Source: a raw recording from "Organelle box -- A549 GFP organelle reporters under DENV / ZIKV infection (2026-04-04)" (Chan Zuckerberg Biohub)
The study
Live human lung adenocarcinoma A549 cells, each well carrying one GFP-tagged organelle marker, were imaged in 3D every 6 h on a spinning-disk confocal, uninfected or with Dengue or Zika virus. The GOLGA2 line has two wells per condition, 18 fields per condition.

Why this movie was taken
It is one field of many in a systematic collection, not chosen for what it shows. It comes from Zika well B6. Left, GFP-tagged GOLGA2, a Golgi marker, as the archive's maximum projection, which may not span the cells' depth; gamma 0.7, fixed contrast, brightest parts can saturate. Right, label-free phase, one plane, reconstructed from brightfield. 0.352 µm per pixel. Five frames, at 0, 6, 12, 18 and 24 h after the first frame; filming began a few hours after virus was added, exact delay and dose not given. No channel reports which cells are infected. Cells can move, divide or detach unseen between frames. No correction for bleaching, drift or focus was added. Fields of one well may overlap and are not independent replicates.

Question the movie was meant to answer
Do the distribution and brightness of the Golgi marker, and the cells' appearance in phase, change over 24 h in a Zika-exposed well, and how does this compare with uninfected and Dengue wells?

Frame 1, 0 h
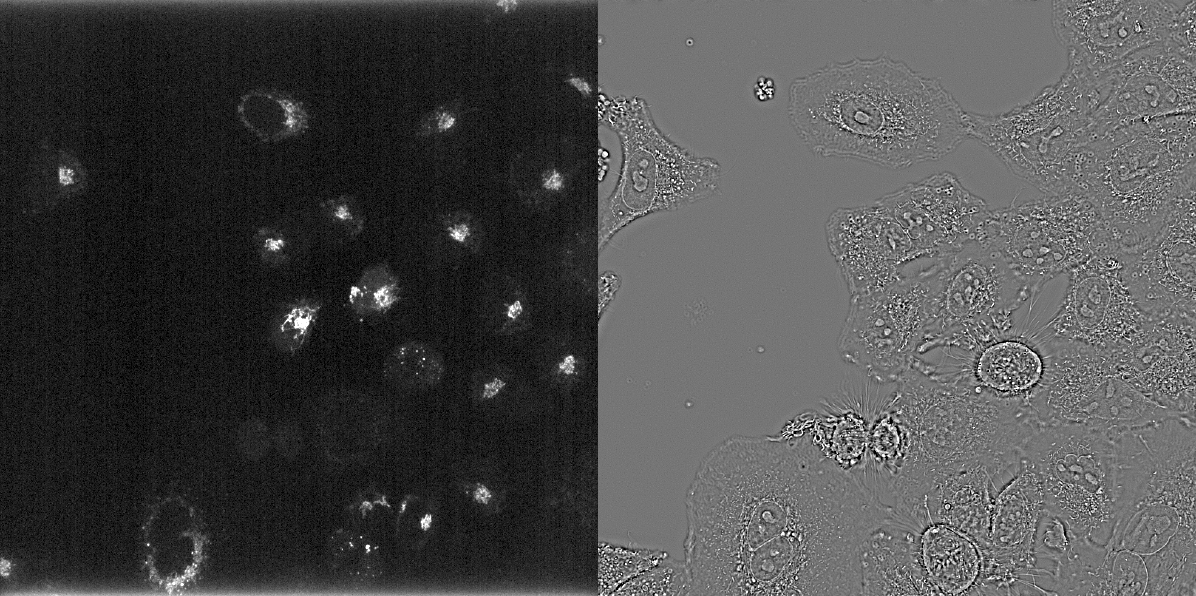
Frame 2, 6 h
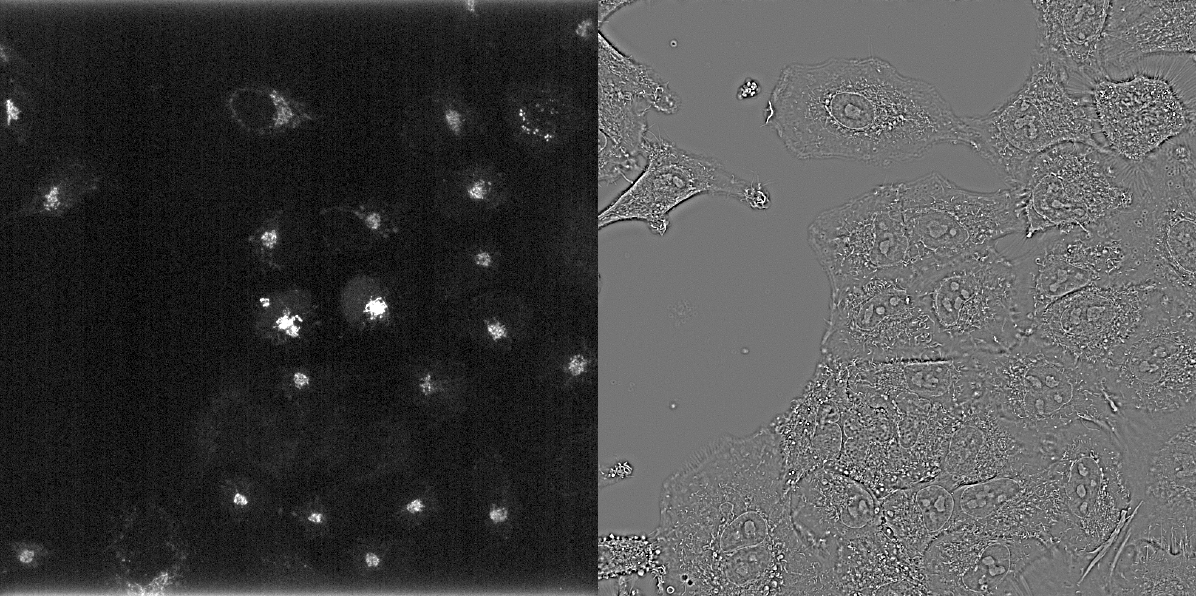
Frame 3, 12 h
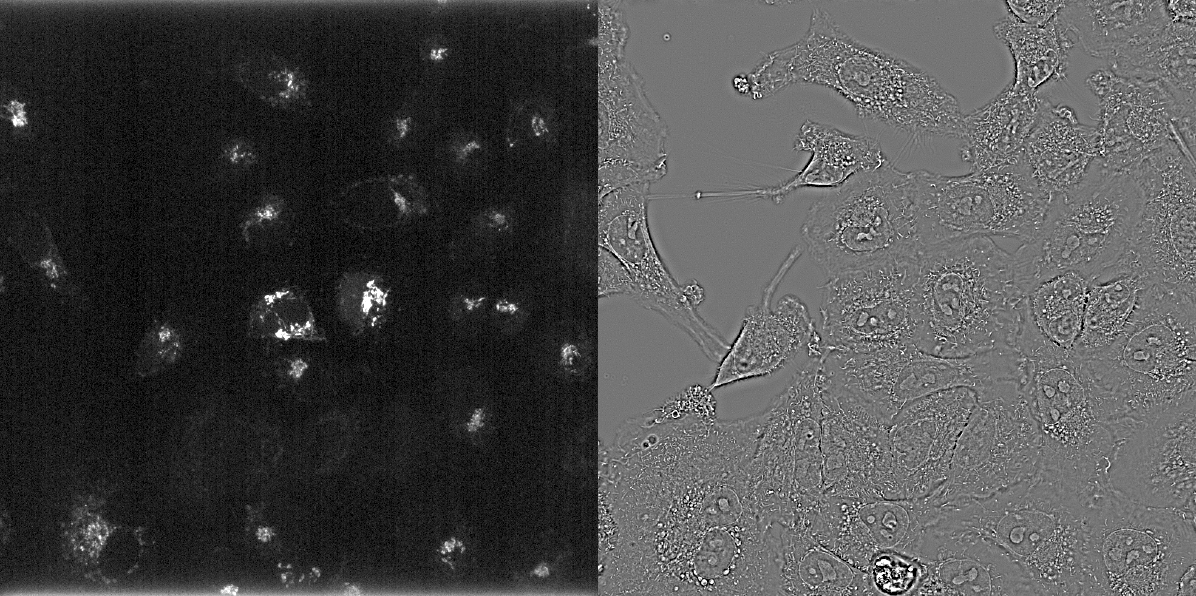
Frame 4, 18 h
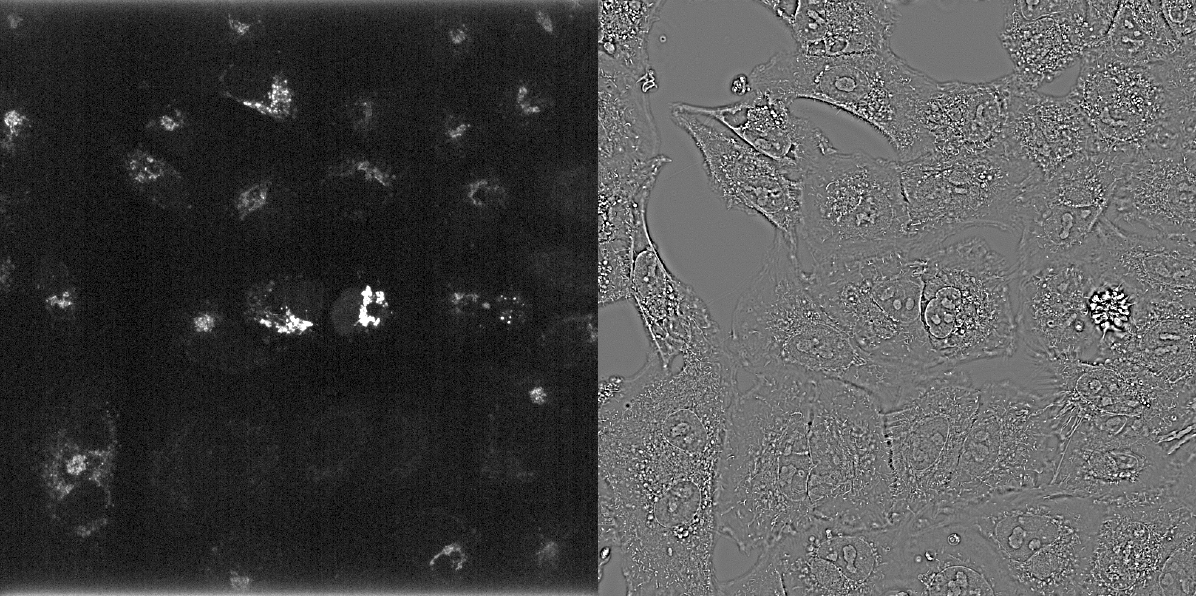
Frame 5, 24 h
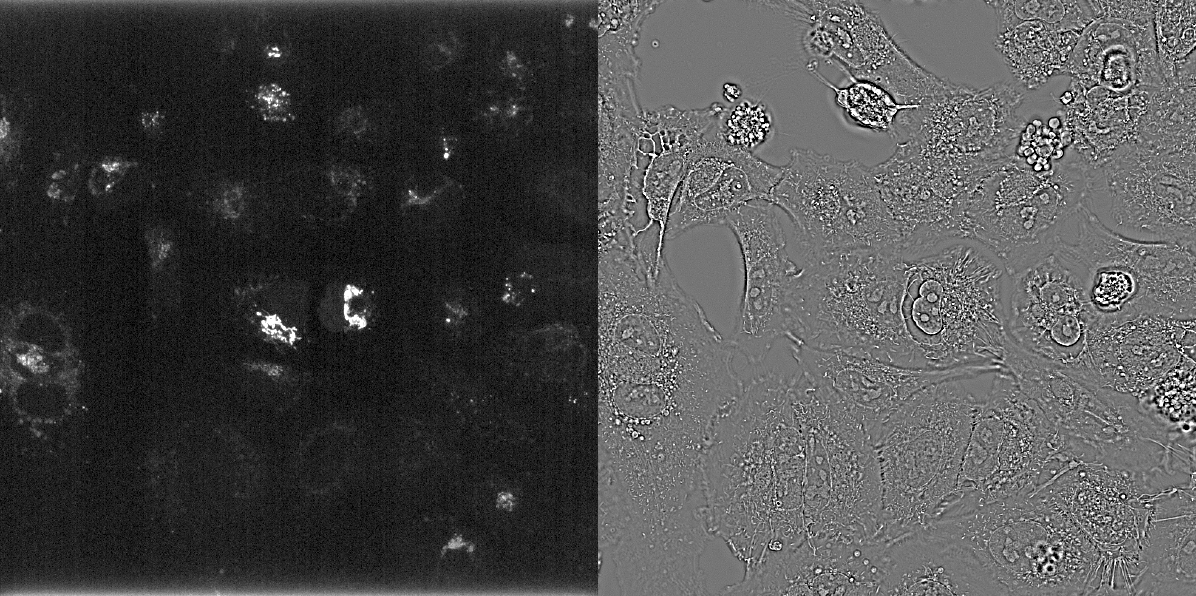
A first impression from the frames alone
The Golgi ribbon opens stepwise around a juxtanuclear body that indents the nucleus. In this cell GOLGA2 is a dense mass at 6 h, a coarse flank band at 12 h, a ring-like figure at 18 h and a thick C at 24 h, while the nucleus becomes lobed and is pushed to the opposite side. Weaker rings and arcs appear in other interphase cells from 12-18 h, so this is not only an effect of extreme marker expression. The Golgi appears to be displaced by a growing object rather than fragmenting. Compact ER bodies beside bent nuclei are described in Zika-infected cells, so such a body is the leading inference. An aggresome, an enlarged centrosomal vesicle cluster or a vacuole would look similar here.

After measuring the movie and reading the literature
Golgi opens around a zone beside the nucleus
In one cell from a Zika-exposed well the Golgi went from a compact clump to a large C around an unmarked zone beside a lobed nucleus, and weaker opening was seen in 11 of 33 spread cells sampled from three Zika fields but in none of 24 from two uninfected fields.

Not testable here: which cells are infected, what fills the enclosed zone, and what deforms the nucleus. No viral, ER or centrosome marker was filmed. The prediction that could be checked, a nuclear dent facing the zone, failed.

What is seen, in 1 cell: the Golgi is two masses at 0 h, compact at 6 h, a band at 12 h, a gapped ring at 18 h and a thick C at 24 h. Its ring score falls from 0.46 to 0.12, then reaches 1.03 and 1.02, the highest in six movies. The zone is 5-6 µm wide and nearly as dark as background. Projection and clipping may alter the walls but cannot create a dark hole. The nucleus is lobed at 18 and 24 h, but its notch is on the far side; its near face is flat at 24 h, with Golgi between it and the zone. It was not progressively pushed away. A growing body is inferred, not seen.

Is opening linked to virus exposure? With condition hidden and phase shown, at 18 h and peak grey at least 80, I counted arcs or rings around cytoplasm in 11 of 33 non-rounded crops from three Zika fields, 1 of 12 from one Dengue field and 0 of 24 from two uninfected fields. Without the main movie, whose cells I could recognise, it is 7 of 22. An earlier, looser count at 24 h gave 18 of 48, 4 of 16 and 2 of 32. At matched peak brightness the fraction scoring above 0.4 rose in 3 of 3 Zika fields (0.27 to 0.67, 0.10 to 0.22, 0.07 to 0.45) and the Dengue field (0.15 to 0.49); uninfected fields went 0.09 to 0.06 and 0.21 to 0.24. The late levels overlap: one Zika field (0.22) does not exceed one uninfected field (0.24). Fields are few and cells within one are not independent. This supports an association in these fields, not a cause, nor a Zika-specific effect.

The leading explanation is a perinuclear flavivirus replication compartment with Golgi on its surface, about 45% for this cell. It is published: Zika-infected SNB19 cells form a toroidal viroplasm beside a bean-shaped nucleus with GM130 at its core and around it, and ER compartments have been filmed growing. Small size and the misplaced notch count against it. A ribbon opened by extreme marker expression, an aggresome, or cell-cycle unwrapping remain.

What is left as new is a same-cell Golgi sequence in A549, which I did not find in print, and one far-side nuclear notch.

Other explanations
1. Ribbon opened around the centrosome by very high GOLGA2-GFP or Golgi swelling, about 25% for the focal cell. For: objects of sum >40k also score high in uninfected UN_5 (median 0.52, n=7; main 0.70, n=7). Against: the same cell was compact at 6 h at similar brightness. It does not explain the difference at moderate brightness.
2. Cell-cycle unwrapping: ribbons leave the centrosome in S phase and encircle the nucleus in G2 (PMC7290758, abstract opening). About 10%. Fits perinuclear wraps, not a C around cytoplasm. S-phase arrest by Zika could make it look infection-linked.
3. Aggresome or centrosomal vesicle cluster, about 12%; not separable.
4. Vacuole or early dying, about 5%. For: nuclear lobing, pale crescent outside the nucleus. Against: no vacuole in the C; cell stays spread.
5. Projection, clipping or focus, about 3%. A maximum projection can merge depths, close gaps or hide walls; gamma and clipping thicken walls. They cannot make a dark hole, which persists in two frames 6 h apart, but they could make the opening look more or less complete. 6 h spacing cannot show whether opening was stepwise.

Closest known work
Nearest, PMC8699624 (opened in passages): Zika in SNB19 cells; compact toroidal ER viroplasm beside the nucleus in 60% of infected cells at 24 h, nucleus bean-shaped next to it, GM130 at its core and around it (Fig. 3g' caption); Dengue 2 forms similar viroplasms. Same: protein, virus, broad timing, Golgi layout. Differs: fixed cells with viral markers, another cell type, concavity next to the viroplasm. Left as new: only a same-cell sequence of the Golgi opening in A549, and a far-side nuclear notch in one cell.
PMC13517270 (opened in passages): Golgi more dispersed, at surface and/or core of the Zika compartment; NS3 alone gives a similar layout. Fixed staining.
PMC10754076 (opened in passages): live growth and merging of perinuclear ER compartments; ER, not Golgi.
PMC8648732 (opened in passages): GM130 expansion/dispersal in Dengue and Zika cells fixed at 48 h; no C around a body in the passages read.
PMC7290758 (search opening only): cell-cycle rival.
PMC3447744 (search opening only): cytomegalovirus juxtanuclear body with kidney-shaped nucleus.

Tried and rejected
Measurements against the reading:
- Zika field ZIKV2_5 late (18-24 h) fraction above 0.4 is 0.24, below uninfected UN_5 at 0.29; at matched peak brightness 0.22 versus 0.24. Its own rise (0.10 early) and medians (0.28 versus 0.19) still differ.
- UN_5 rose slightly without virus: 0.24 to 0.29, 0.21 to 0.24 matched. The main field already scored 0.31 at 0-6 h.
- At peak 150-230, ZIKV2_5 (0.22) is close to UN_5 (0.19). Objects with peak <80 score high everywhere, UN_5 included (0.39).
- An uninfected object scored 0.84.
- Dengue strict count is only 1 of 12, although its score rises like Zika.
- Median area and solidity do not separate conditions cleanly.
- First sorting of hidden crops counted wraps, dying and ambiguous cells; hence a second count with phase.
- The second count was single-reader and main-movie cells were recognisable (53 is the focal cell); leaving the main movie out gives 7 of 22 against 0 of 24.
- Frame-shift estimates and haze-based nuclear solidity were unusable.

